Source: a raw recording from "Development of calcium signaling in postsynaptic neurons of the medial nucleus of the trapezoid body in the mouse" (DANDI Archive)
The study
The MNTB is an auditory brainstem relay of glycinergic neurons, each driven by a giant glutamatergic synapse, the calyx of Held. The authors imaged calcium in brainstem slices from mice aged one day to three weeks, spanning hearing onset at about day 12, while giving transmitter receptor agonists or trains of electrical stimuli.

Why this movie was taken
It is one recording of many, made to compare receptors and ages; nobody chose it for what it shows. Here NMDA, agonist of NMDA-type glutamate receptors, was applied to a slice from a female mouse at postnatal day 21. Application time and dose are not stored. Left: widefield GCaMP fluorescence (brighter when calcium rises), uncorrected for bleaching. Right: dF/F against each pixel's first 40 s, with a rough linear bleaching correction anchored on the last 40 s, so slow or lasting changes may be distorted; black -2.8%, dark grey none, white +8.3%. Motion is not corrected: paired light and dark edges suggest movement, and uniform shifts may be optical. The clip has 100 frames, about 6 s apart, over 0 to 595.1 s (every second raw frame, pixels binned 4x4). Spatial scale is not recorded.

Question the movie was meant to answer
Does calcium in MNTB neurons at this age change when NMDA is applied, and if so when and in which cells?

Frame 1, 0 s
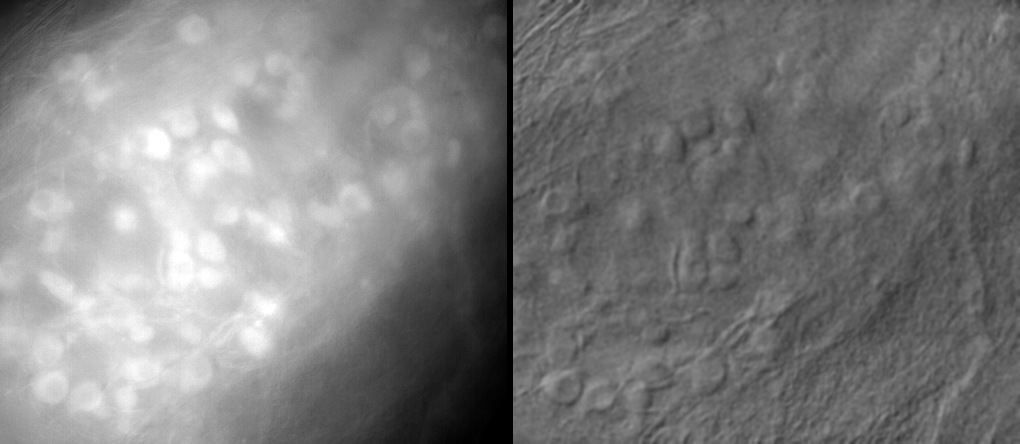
The MNTB principal neurons sit here as a cluster of rounded, compact cell bodies. In life, each is driven by one calyx of Held, which wraps the soma and releases enough glutamate to make it fire reliably with precise timing; the neuron then inhibits its targets with glycine. Fast AMPA receptors carry most of that drive in mature cells. NMDA receptors also admit calcium, but magnesium hinders them near rest. How much they still matter at P21 is open: their synaptic currents are often described as shrinking around hearing onset, whereas other work finds them retained but faster in the mature MNTB, with GluN2C subunits becoming dominant (PMC4929335). Bath NMDA at P21, about nine days after onset, therefore asks whether enough receptors remain, at the synapse or elsewhere on the cell, to raise somatic calcium directly or by depolarising the cell and opening calcium channels.

For now the neurons appear to be at baseline. GCaMP is unevenly bright among somata, but one frame cannot separate indicator expression and depth from resting calcium. Several cells show a bright rim around a dimmer centre, consistent with indicator kept out of the nucleus; a few very bright, filled ones may be strong expressors or calcium-loaded, stressed cells, which are common near the cut surface of slices (PMC11232372). Thin strands nearby are probably axons or dendrites. In dF/F no soma stands out as uniformly raised: the paired light and dark edges also outline fibres, so they report slight tissue drift, not calcium.

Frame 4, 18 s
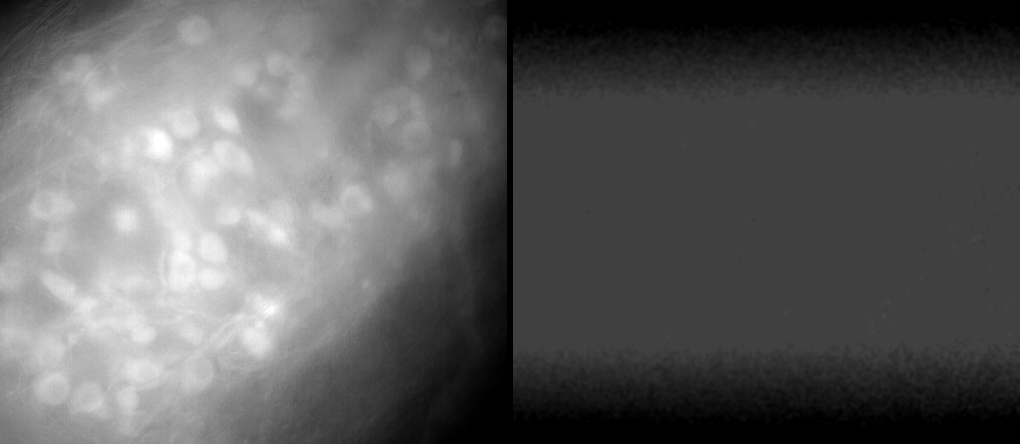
The MNTB neurons show no calcium response over these 18 s. The same somata keep their relative GCaMP brightness and dim rims or centres, and no cell brightens apart from its neighbours. The modest dimming is shared by somata and surrounding neuropil, which fits bleaching or illumination better than many neurons lowering calcium together. This says nothing yet about NMDA sensitivity, since the agonist may not have reached the cells.

The blank dF/F at 18 s is not evidence of silent cells: this frame sits midway through the baseline period, so if the reference is a median, most pixels would read zero by construction. The dark bands run straight across the field regardless of cells and fibres, so they are probably a lighting or camera effect. The paired edges around somata and fibres fade steadily from 0 to 12 s, supporting the earlier reading of slow slice drift, here approaching its reference position.

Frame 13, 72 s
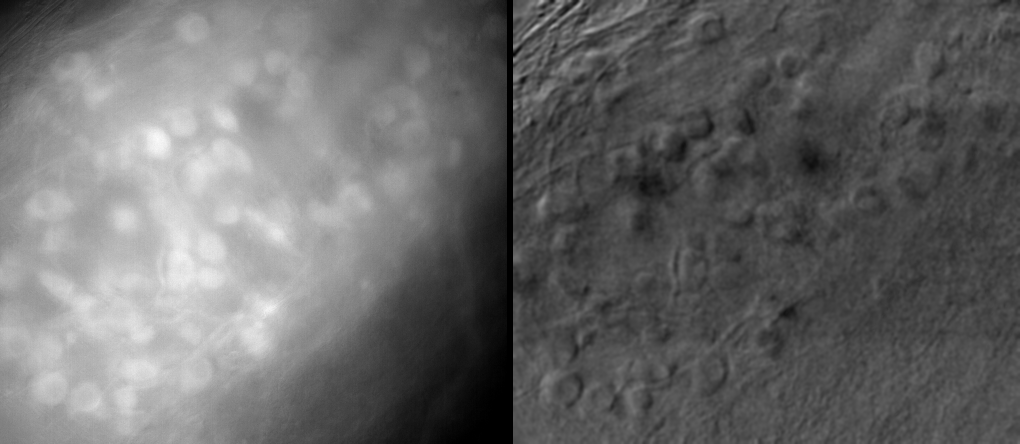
The MNTB neurons still show no calcium rise that could be called an NMDA response: through 72 s no soma brightens as a whole. The local signal runs the other way. Two diffuse patches darken, one faintly by 24 s and both clearly by 36 s, and they persist and deepen while the lighting bands come and go. They begin within the baseline period and stay confined, so general bleaching or flicker explains them poorly. Both lie mainly over dim tissue between focused somata, though by 72 s the darkening near the bright cluster also includes a neighbouring round soma. Calcium may be falling there in deeper, out-of-focus neurons or in neuropil, perhaps after an earlier elevation; local movement in depth remains possible.

By 72 s the slice has shifted slightly sideways and the soma rims look softer, suggesting some defocus. The paired edges on cells and fibres therefore report movement, and could hide a small calcium change in individual neurons.

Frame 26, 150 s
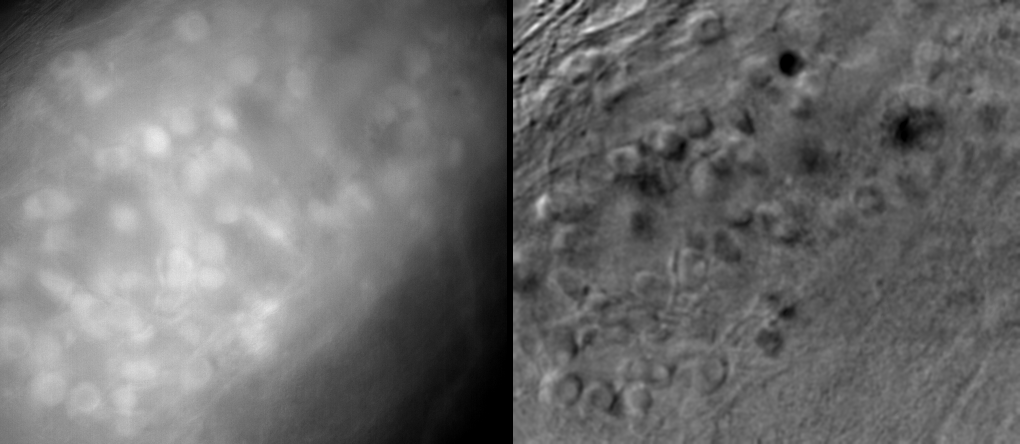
Individual MNTB neurons are losing GCaMP signal one at a time, and still none shows a clear calcium rise. At the lateral edge of the cluster, dim tissue beside a large ring-like soma darkens faintly by 84 s and strongly by 96 s, while the ring-like soma itself keeps its signal; the cell failing there is probably a neighbour lying out of focus. A compact round soma elsewhere loses about 6% of its local fluorescence between 126 and 150 s, most of it within the first 12 s. It stood out in raw GCaMP at 72 s but is darker than its surroundings by 150 s, while its neighbours remain. A few other somata dim more gently from about 96 s.

Staggered, lasting losses confined to single cells argue against bleaching or drift. A neuron with raised resting calcium could have lowered it, but near-disappearance suggests membrane failure and leakage of cytosolic indicator, probably in slice-damaged cells. NMDA excitotoxicity is possible, though no preceding calcium surge is visible and the earlier patches began during baseline. Those patches may likewise be out-of-focus neurons losing indicator.

The tissue is also moving in depth or its haze is thinning: next to the brightest soma, a cell that was a blur becomes a recognisable ring and slowly gains a little on its surroundings. That gain had begun at the start of the recording, so it is probably focus, not calcium. The field-wide lightening from 102 to 132 s is only about 1.5% and no soma rises above it. It is more likely lighting than calcium, but a weak response in the neuropil would also spread into cell-free tissue as scattered light.

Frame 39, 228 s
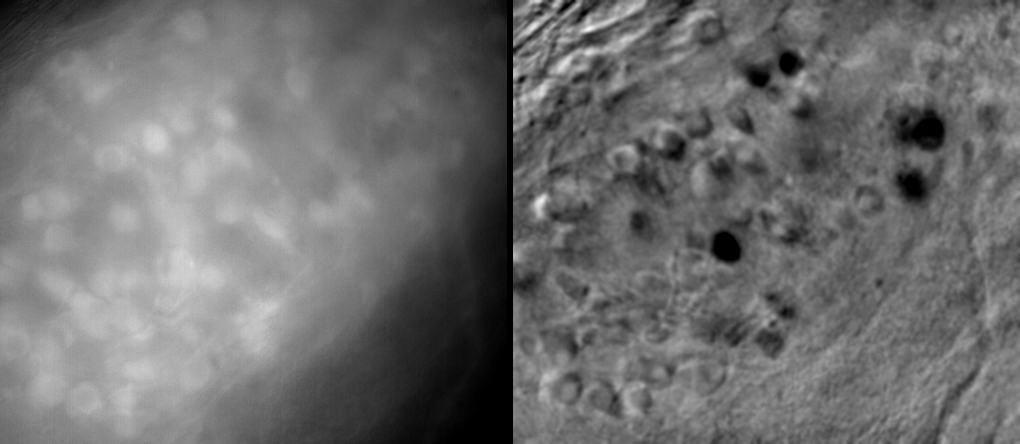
More MNTB neurons are losing GCaMP signal, each on its own schedule, and still none shows a clear calcium rise first. A round soma in the middle of the cluster starts to fall at about 156 s, is dark by 174 s, and ends darker than its surroundings. A lateral soma follows from about 190 s. Between 204 and 228 s the large ring-like soma beside the earlier lateral patch and one next to the first lost cell go too. From about 174 s a broad, soft-edged loss of some 2% also develops among the lower somata where no cell is sharply outlined, probably another neuron lying out of focus. None recovers, and the central soma has almost gone from raw GCaMP while its neighbours remain.

Whole-soma loss within tens of seconds, without return, strengthens the case for membrane rupture and indicator leakage over a fall in resting calcium. The quickening pace could mean NMDA overload or swelling is killing vulnerable cells, but slice damage or light stress would also fit, and a brief surge may be missed between frames. The diffuse patch between somata looks paler now in dF/F, yet its local deficit in raw GCaMP has not recovered, so indicator loss from a defocused cell remains the best reading there. The cell emerging beside the brightest soma is now a crisp ring around a dim nucleus, while most others blur, and growing paired edges on fibres also indicate continuing drift, partly in depth.

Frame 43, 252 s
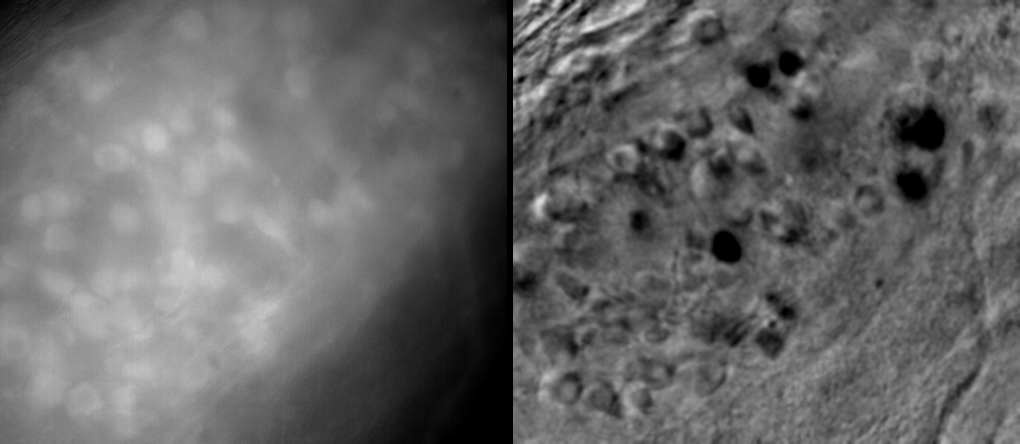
Neurons that had already begun to lose GCaMP signal are now finishing, and no soma clearly starts a new abrupt loss or shows a calcium rise. The soma beside the first lost cell, only partly dark at 228 s, is dark throughout by about 240 s. In the lateral group the loss widens over the same period until it joins the neighbouring dark area, and the lower lateral soma deepens. Loss that completes and then holds fits indicator draining from a ruptured cell better than a reversible fall in calcium. The quickening pace I noted at 228 s has not continued, which weakens the idea of a spreading NMDA-driven wave of death.

One soma within the cluster behaves differently: its centre darkens gradually, yet the cell remains visible in raw GCaMP. That could be a slow leak, falling calcium or a shift in depth. Most other neurons persist, their paired edges still reporting drift, so widespread NMDA-evoked calcium entry remains undetected.

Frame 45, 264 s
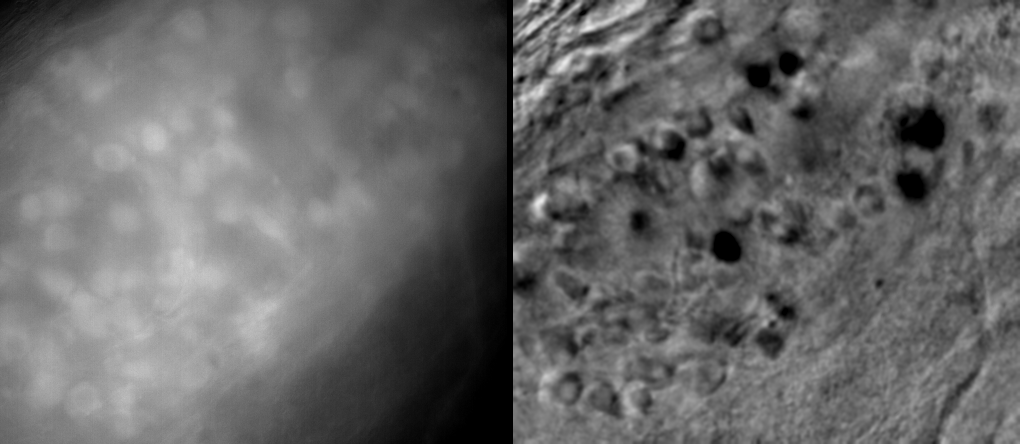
The MNTB neurons hold steady over these 12 s: no soma clearly starts losing GCaMP signal, none recovers, and none shows a distinct calcium rise. The central soma and the upper and lateral cells that went dark earlier keep the same outlines and depth. Surviving neighbours fade only in step with the tissue around them, which by now has lost roughly a tenth of its fluorescence, and keep the same drift-related edges. The soma with the darkened centre also stays much as it was, so its slow leak, calcium fall or depth shift remains unresolved.

The brief darkening at 258 s is not a neuronal event. It covers fibres and cell-free tissue at opposite margins and reverses by 264 s, as a lighting change would. A rounded cell near the upper margin looks slightly lighter at 264 s, but the lighting changes most there, so I would not call it calcium entry.

The pause fits separate failures of vulnerable neurons better than continuous spread from cell to cell, though 12 s is short. NMDA may not yet have arrived, or may evoke too little somatic calcium to detect.

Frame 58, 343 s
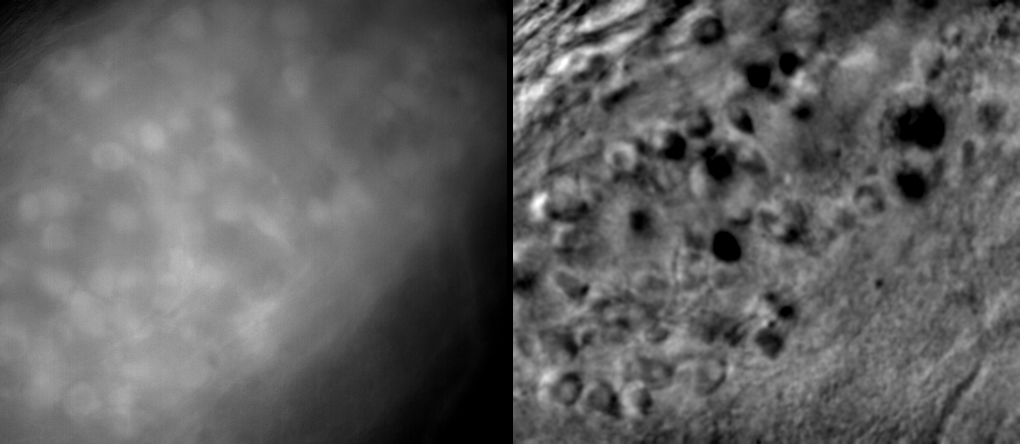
MNTB neurons resume losing GCaMP signal, ending the pause I noted at 264 s. In the upper cluster just above the central cell lost earlier, an area already partly shaded at 264 and 277 s darkens sharply by 289 s and deepens until about 319 s. It does not recover by 343 s. The loss is broad and soft, while the rim of a ring-like soma can still be made out against it in raw GCaMP, so the failing neuron may lie behind that soma. A fainter, diffuse loss of about 2% follows from about 295 s into the 330s, above the upper row of somata, probably from another cell out of focus.

Mild shading followed by a fast, lasting drop again suggests a failing membrane leaking indicator, though a fall in calcium cannot be strictly excluded. The pale area beside the sharper loss was there beforehand and barely changes, so it is not a calcium response in a neighbour.

The other lost cells stay dark, and the soma with the darkened centre remains unresolved. Dark edges on a few somata in the upper row strengthen gradually, probably from drift. The lightening at 301 s spans cell-free tissue and fades again. Two separated losses still favour sporadic failure of vulnerable cells, with no NMDA-evoked calcium rise detected.

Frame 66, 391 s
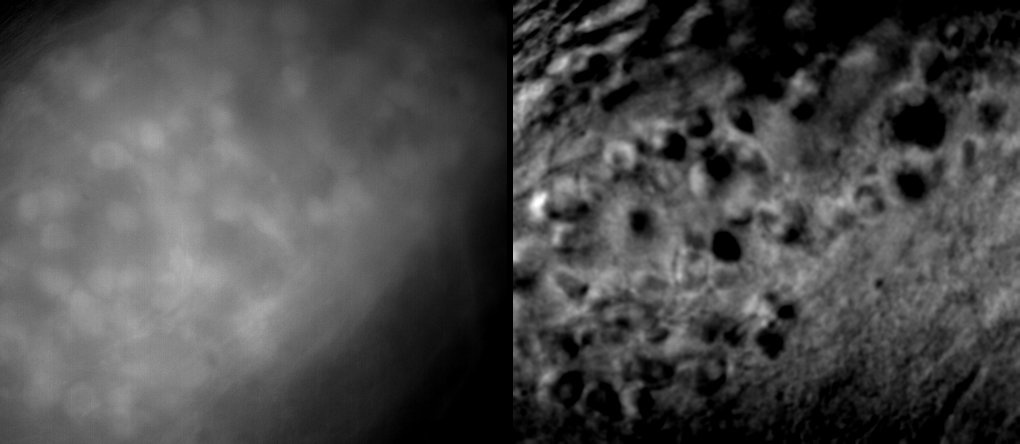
The MNTB neurons are largely stable over these 48 s: no soma clearly begins a new loss of GCaMP signal, none recovers, and none shows a distinct calcium rise. The central soma, the one above it and the upper cells all stay dark with unchanged outlines, as expected if their indicator has leaked out for good. Only the large lateral loss seems to fill in a little further, probably indicator still draining from the adjoining soma. Surviving neighbours remain visible in raw GCaMP, and the pale patches beside lost cells were already present and do not grow.

The strong darkening at 391 s is not calcium falling in many neurons. It reaches cell-free tissue and fibres at opposite margins together while mid-field cells change little, so it is probably lighting, and it makes somata near those margins unreadable for now.

With no new abrupt loss since about 319 s, the few vulnerable neurons may mostly have failed already. If NMDA has reached the slice, its somatic calcium signal remains below detection here.

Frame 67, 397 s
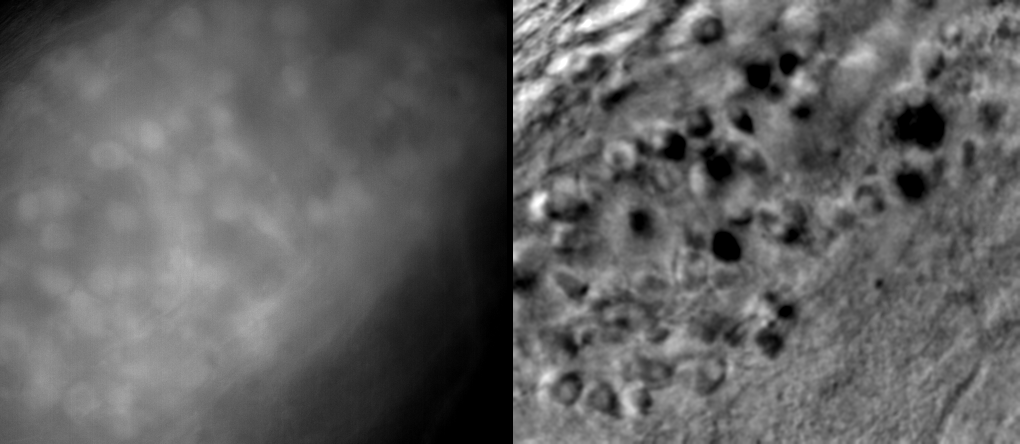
The MNTB neurons show no real calcium change over these 6 s. The widespread darkening at 391 s reverses in somata, fibres and cell-free tissue at both margins at once, while the mid-field cells hardly change. That supports the lighting explanation and rules out a lasting calcium fall or mass indicator loss in the marginal neurons.

With those margins readable again, the two compact somata near the upper edge are still dark, as are the central soma and the large lateral group, so their losses do not depend on the lighting. The lowest row of somata instead regains pale interiors with partial dark rims, and these cells remain visible in raw GCaMP. They have probably kept their indicator and only shifted or defocused slightly. The soma with the darkened centre is unchanged and still unresolved. No neuron brightens beyond the shared recovery, so an NMDA-evoked somatic calcium rise remains undetected.

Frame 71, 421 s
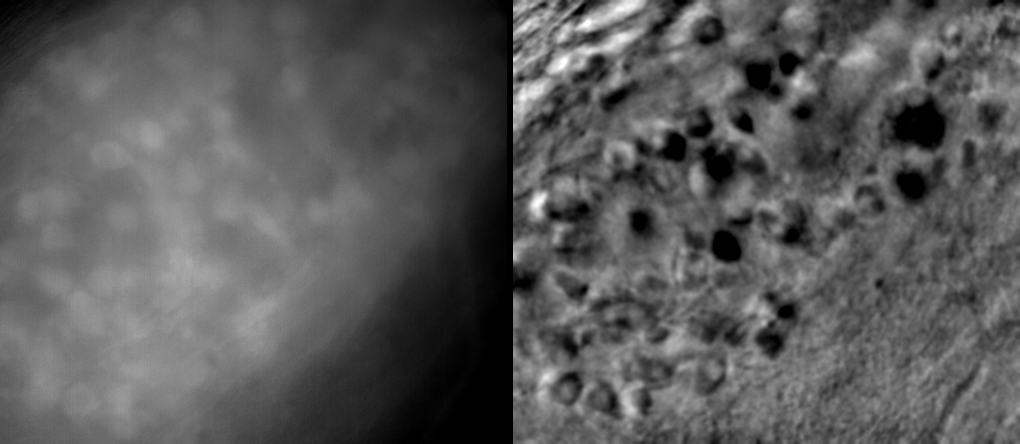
The MNTB neurons hold nearly steady over these 24 s: no soma clearly begins an abrupt loss of GCaMP signal, none recovers, and none shows a calcium rise. The one progression is in the large lateral loss, where a paler part between its two dark lobes gradually fills in until they form one dark area by 421 s. This continues the slow widening seen up to 391 s and probably reflects the last indicator draining from the adjoining soma. A small soma just above it looks slightly darker, but too weakly to separate from drift.

The central soma and the other lost cells stay dark, and the soma with the darkened centre is unchanged and still unresolved. Survivors fade only in step with the tissue around them, which has now lost about a fifth of its fluorescence, and keep their pale or dark rims. They show neither the rise expected from strong NMDA-driven calcium entry nor further sign of failing. Without the application time, this cannot distinguish insensitive cells from agonist that has not arrived.

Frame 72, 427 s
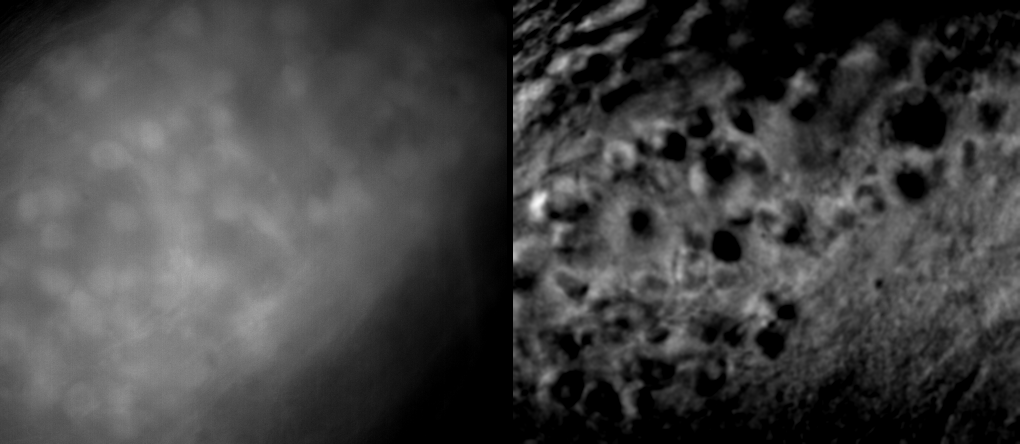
The MNTB neurons show no calcium response that can be separated from a change in lighting over these 6 s. The darkening deepens toward two opposite margins and takes in somata, fibres and cell-free tissue together, while mid-field cells barely change. This is the pattern that reversed between 391 and 397 s, so a simultaneous calcium fall in the marginal neurons is unlikely.

The lower somata that seem newly dark sit within this gradient. One ring-like cell keeps a paler centre inside its dark rim, and the irregular dark patch above it was already present at 421 s and deepens along with its surroundings, so neither counts as a new loss of indicator. Mid-field, the central lost soma keeps its outline and the soma with the darkened centre is unchanged. Surviving neighbours neither brighten nor fail, so NMDA-evoked somatic calcium entry remains undetected there. Cells near the margins cannot be judged in this frame.

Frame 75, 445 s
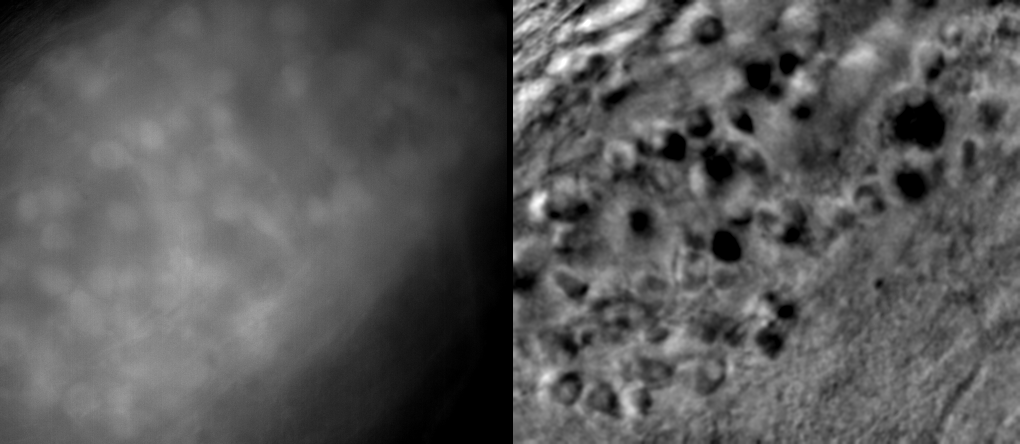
The MNTB neurons show no NMDA-like calcium rise over these 18 s, and none clearly begins losing its GCaMP signal. The marginal darkening persists through 433 s, then lifts by 439 and 445 s in somata, fibres and cell-free tissue together. This second full reversal supports a lighting change over a calcium fall and recovery in many neurons.

With the margins readable again, the two compact upper somata are still dark, as expected if their indicator has leaked away. The lower somata regain paler interiors inside partial dark rims, so they have probably kept most of their indicator and mainly shifted or defocused. An upper-edge soma likewise shows a dark rim around a paler middle, so I would not count it as lost. The large lateral loss regains a paler fringe as the lighting lifts, but its upper edge stays about 1% below its earlier level relative to nearby tissue, so at least part of the filling-in at 421 s was a real, lasting loss. Mid-field, the central lost soma and the one with the darkened centre are unchanged.

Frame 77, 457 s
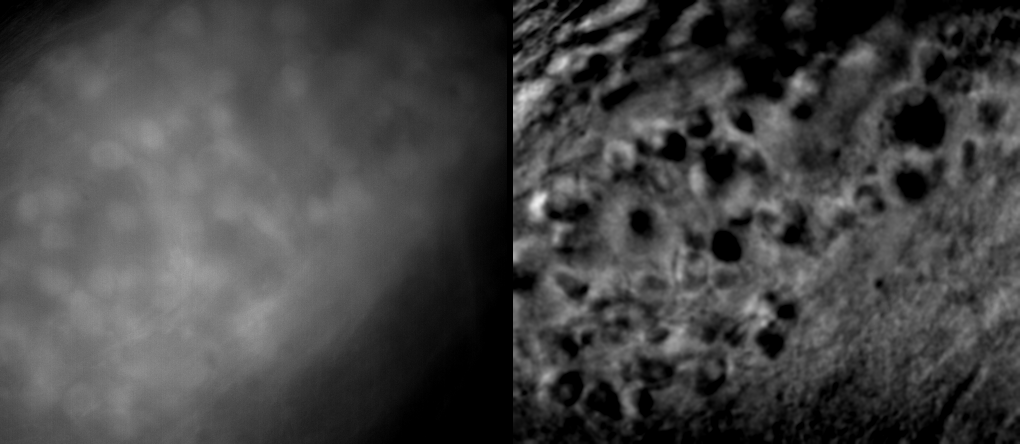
The MNTB neurons show no resolvable calcium change over these 12 s. The marginal darkening returns by 451 s and holds at 457 s, again taking in somata, fibres and cell-free tissue together while mid-field cells barely change. Having reversed twice before, it is most likely lighting, not a third synchronous fall in calcium.

Within the readable middle of the nucleus, the lost somata keep their outlines, including the central cell and the pair at the border with the fibre-rich tissue. The soma with the darkened centre also stays the same and remains unresolved. The ring-like lower cell keeps its paler interior even as its surroundings darken, which suggests it still holds indicator. No surviving neuron brightens above its neighbours, so any NMDA-driven calcium entry stays below detection there; cells near the two margins cannot be judged for now.

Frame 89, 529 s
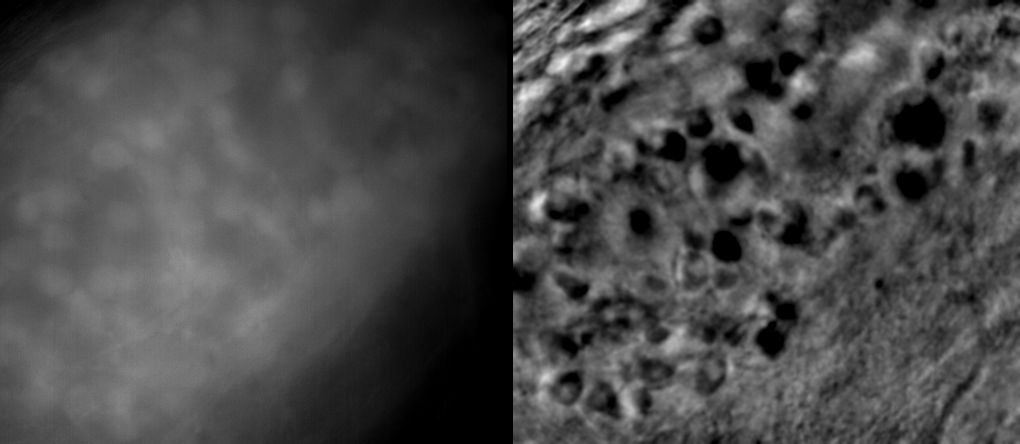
Two more MNTB neurons give up GCaMP signal, one of them already counted as lost, and no neuron shows a calcium rise. The lower soma of the pair bordering the fibre-rich tissue is still mottled at 481 s, darkens by 493 s and is almost uniformly dark from 505 s; this cell had been fading slowly, and my 457 s note treated it as finished too early. In the upper cluster, the ring-like soma that had stayed visible beside the earlier loss fades from about 470 s, and its rim can no longer be made out by about 480 s, filling the notch in the dark area. This second loss is ring-shaped, as expected when a soma in focus loses cytoplasmic indicator around a dim nucleus, whereas the earlier one there was broad and soft. It is therefore probably a second, overlapping neuron, not the same cell draining further.

Both changes hold at 529 s, when the lighting again resembles that at 481 s, so they are cellular. They probably reflect leaking indicator, although a calcium fall cannot be excluded. The marginal darkening lifts, returns and lifts again, leaving the ring-like lower cells pale inside, so they probably keep their indicator. The soma with the darkened centre has not changed abruptly. Loss confined to these cells, with neighbours steady, still offers no evidence of NMDA-driven calcium entry.

